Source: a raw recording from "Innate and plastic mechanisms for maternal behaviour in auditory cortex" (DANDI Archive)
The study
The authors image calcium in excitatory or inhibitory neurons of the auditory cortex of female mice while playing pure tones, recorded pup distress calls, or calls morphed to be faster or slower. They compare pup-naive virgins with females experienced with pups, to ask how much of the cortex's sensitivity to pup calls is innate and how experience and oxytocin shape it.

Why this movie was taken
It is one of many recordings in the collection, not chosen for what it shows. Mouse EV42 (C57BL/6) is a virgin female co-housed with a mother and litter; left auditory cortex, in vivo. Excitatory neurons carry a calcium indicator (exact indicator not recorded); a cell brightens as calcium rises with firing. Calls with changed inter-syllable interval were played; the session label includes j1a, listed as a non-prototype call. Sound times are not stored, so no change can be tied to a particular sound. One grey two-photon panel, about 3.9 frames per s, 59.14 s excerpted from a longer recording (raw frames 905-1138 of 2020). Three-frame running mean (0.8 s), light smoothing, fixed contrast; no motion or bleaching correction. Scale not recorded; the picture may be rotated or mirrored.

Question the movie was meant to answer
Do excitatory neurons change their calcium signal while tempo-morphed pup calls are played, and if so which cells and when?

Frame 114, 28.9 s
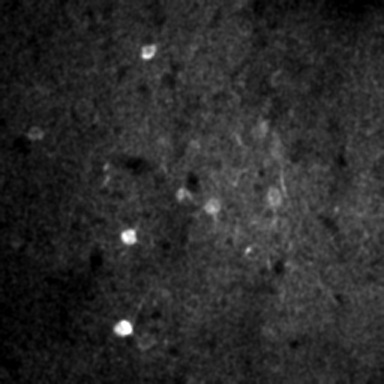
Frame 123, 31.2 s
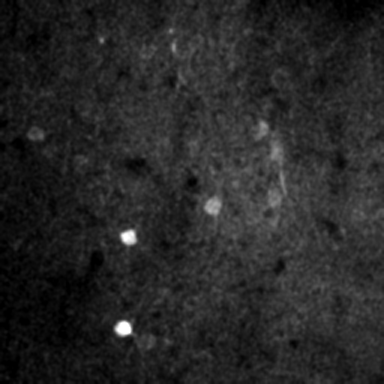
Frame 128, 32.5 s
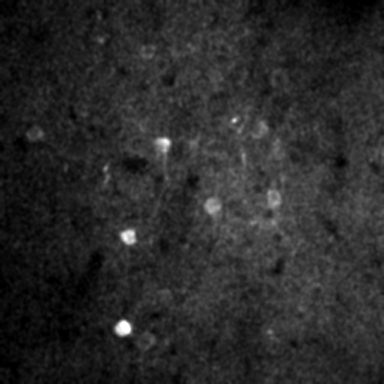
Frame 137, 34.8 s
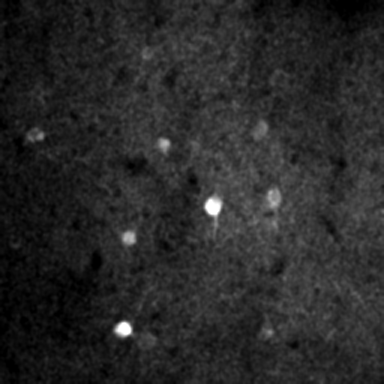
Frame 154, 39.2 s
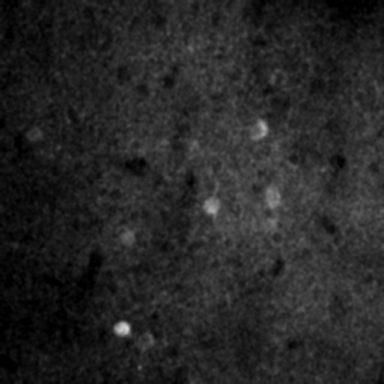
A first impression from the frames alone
Ten-second somatic calcium plateau with little sign of calcium in its dendrite, unlike the later burst. Seen: the soma is saturated or nearly so from about 28.7 to 38.4 s. The process is a faint thread at 28.7-30.2 s and is not evident at 31.2-34.8 s while the soma stays saturated. It reappears faintly at 40.5 s. At 48.4-48.9 s the soma reaches similar display saturation, but the process is sharp and other short neurites radiate from the cell. Known: spikes that spread back into dendrites raise calcium there, and thin processes clear it quickly. Inference: much of the plateau may not be sustained high-rate firing. Slow somatic or nuclear clearance, store release, or sparse spikes that fill the dendrite weakly are alternatives. This weakens the summary's view that repeated firing is likelier, although the re-rises still argue for some bursts.

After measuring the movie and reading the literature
Flat bright cell hides repeated bursts
A brain cell that looks steadily bright for ten seconds really rises and falls every couple of seconds, and its thin branch, though fainter than during the cell's sharpest bursts, is not dark and brightens with most of the rises counted.

The question is whether this auditory-cortex neuron held a ten-second calcium rise that its thin process did not share. If so, slow clearance or internal stores, rather than firing, might explain it. No spikes were recorded, so firing can only be inferred, and everything below concerns one cell in one mouse.

The observation is partly right. From 28 to 38 s the soma is mostly at the display ceiling, and its process is about a quarter as bright as in the burst at 48-49 s. But the flat top comes partly from the contrast setting. Recovered from unclipped edge pixels, a method checked on unclipped and artificially clipped frames, the soma shows seven peaks between 28 and 42.3 s. Where it is not re-excited it decays in about 1.3-2.3 s, too fast for a passive tail.

Nor is the process silent. Over 30.6-38.4 s it read 88, against 1 +- 17 along the same path turned around the soma, and it is visible at 34.6 s. By one fixed rule, process pulses accompany 9 of 11 soma peaks here, and 5 of 7 and 9 of 12 in two more recordings of apparently the same cell; no time-shifted copy did as well in any of the three.

Three results speak against too strong a reading. Inside the plateau the count is 5 of 7, which shifting within the plateau equals or beats 22% of the time. The continuous correlation there is stronger, 0.59-0.63 against at most 0.29 for shifted copies, yet one of seven rotated paths reached 0.48. And the process carries only about 0.5-0.6 of the signal that the later burst predicts, lowest at 31-34 s and recovering by 40 s.

The best reading, about 75%, is repeated moderate bursts, with the process clearing faster than the soma. Faster dendritic signals, coupled to the soma and fading for small events, are published for layer 5 neurons in awake mice (PMC6974354); some layer 2/3 branches need bursts before calcium enters (PMC8979587). The reader's idea of sparse firing that fills the process weakly survives. Only the 31-34 s shortfall is left as possibly new. Its cause is untested: weak invasion, inhibition, store release, a drift of 1-2 px or estimation error would all do.

Processing could have made part of this. Fixed contrast produced the flat soma; the three-frame mean (five in rec_15980589) blunts brief process pulses more than the slow soma and so exaggerates the mismatch; smoothing lowers thin-process contrast. The excerpt does not cut the episode, but sound times are missing. The record does not mention it, and the paper could not be opened.

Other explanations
(1) Slow somatic or nuclear clearance or a passive tail as main cause of the plateau. For: soma outlasts process. Against: decay of 1.3-2.3 s and 7 re-rises. About 7%. Nucleus and cytoplasm were not separated.

(2) Store release in the soma. For: lowest process signal per influx at 31-34 s (0.02-0.04 against 0.065-0.096 at 48-50.5 s), and the weak within-plateau event count. Against: process above all rotated controls throughout, even at 31-34 s (63 against max 48). No direct test exists here. About 8% as main cause.

(3) Movement hid the process. For: 1-2 px shift between the plateau and 48 s and imperfect plane match. Against: visible at 30.4, 34.6 and 40-42 s; neighbouring ring cell uncorrelated with process (-0.00) and soma (-0.08), global brightness 0.11 and 0.18, sharpness 0.07 and 0.19. Two other reference rings gave 0.02/-0.29 and -0.08/-0.20, but their contrast was negative, so they were badly placed and count for little. About 7% as main cause; may cost part of the signal.

(4) Soma blur along the path. Against: rotated paths near zero, though one of them correlates at 0.48. About 3%.

(5) Spread-out spikes filling the process less than dense bursts do: compatible with the best explanation, and about 40% as the reason for the shortfall.

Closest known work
Nearest: PMC6974354 (opened, passages read), V1 layer 5 soma, trunk and tuft with GCaMP6s in awake mice. Same: slower rise and decay in soma than dendrites; coupled events (soma-trunk peak correlation 0.74); smaller events more often fall below detection further out; even fairly large soma events sometimes missing distally. Differs: area, layer, distances of 170 um, many cells, ex vivo calibration. Left as new: only the brief 31-34 s shortfall next to the soma, in one cell and one episode.

PMC8979587 (opened, passages read): layer 2/3 slices; some branches show little calcium with single back-propagating spikes but more with bursts. Differs: controlled spikes; branches >75 um from the soma for the burst test.

PMC9795003 (not opened, abstract): calcium develops faster in dendrites than elsewhere in cultured hippocampal neurons.

PMC12929537 (not opened, abstract): spike-evoked dendritic calcium in human layer 2/3 slices.

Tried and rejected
Absence of the process at 31-35 s: rejected. Truly flat soma: rejected. Focus flicker driving the pulses: not supported by the neighbour, brightness and sharpness controls.

My earlier list of six re-rises with process pulses was made by eye; under the fixed rule it is 5 of 7, with 28.9 s failing and 36.9 s kept.

Parallel-line controls were poor because one met a bright neighbouring process at 13 s. The derivative alone correlates at only 0.26 at zero lag, 0.57 at two frames. Inside 30.6-38.4 s alone the undetrended correlation is 0.45, 0.34 with a one-frame lead, so a process lead is not firmly shown there. The soma position in a check was wrong and those values were discarded.

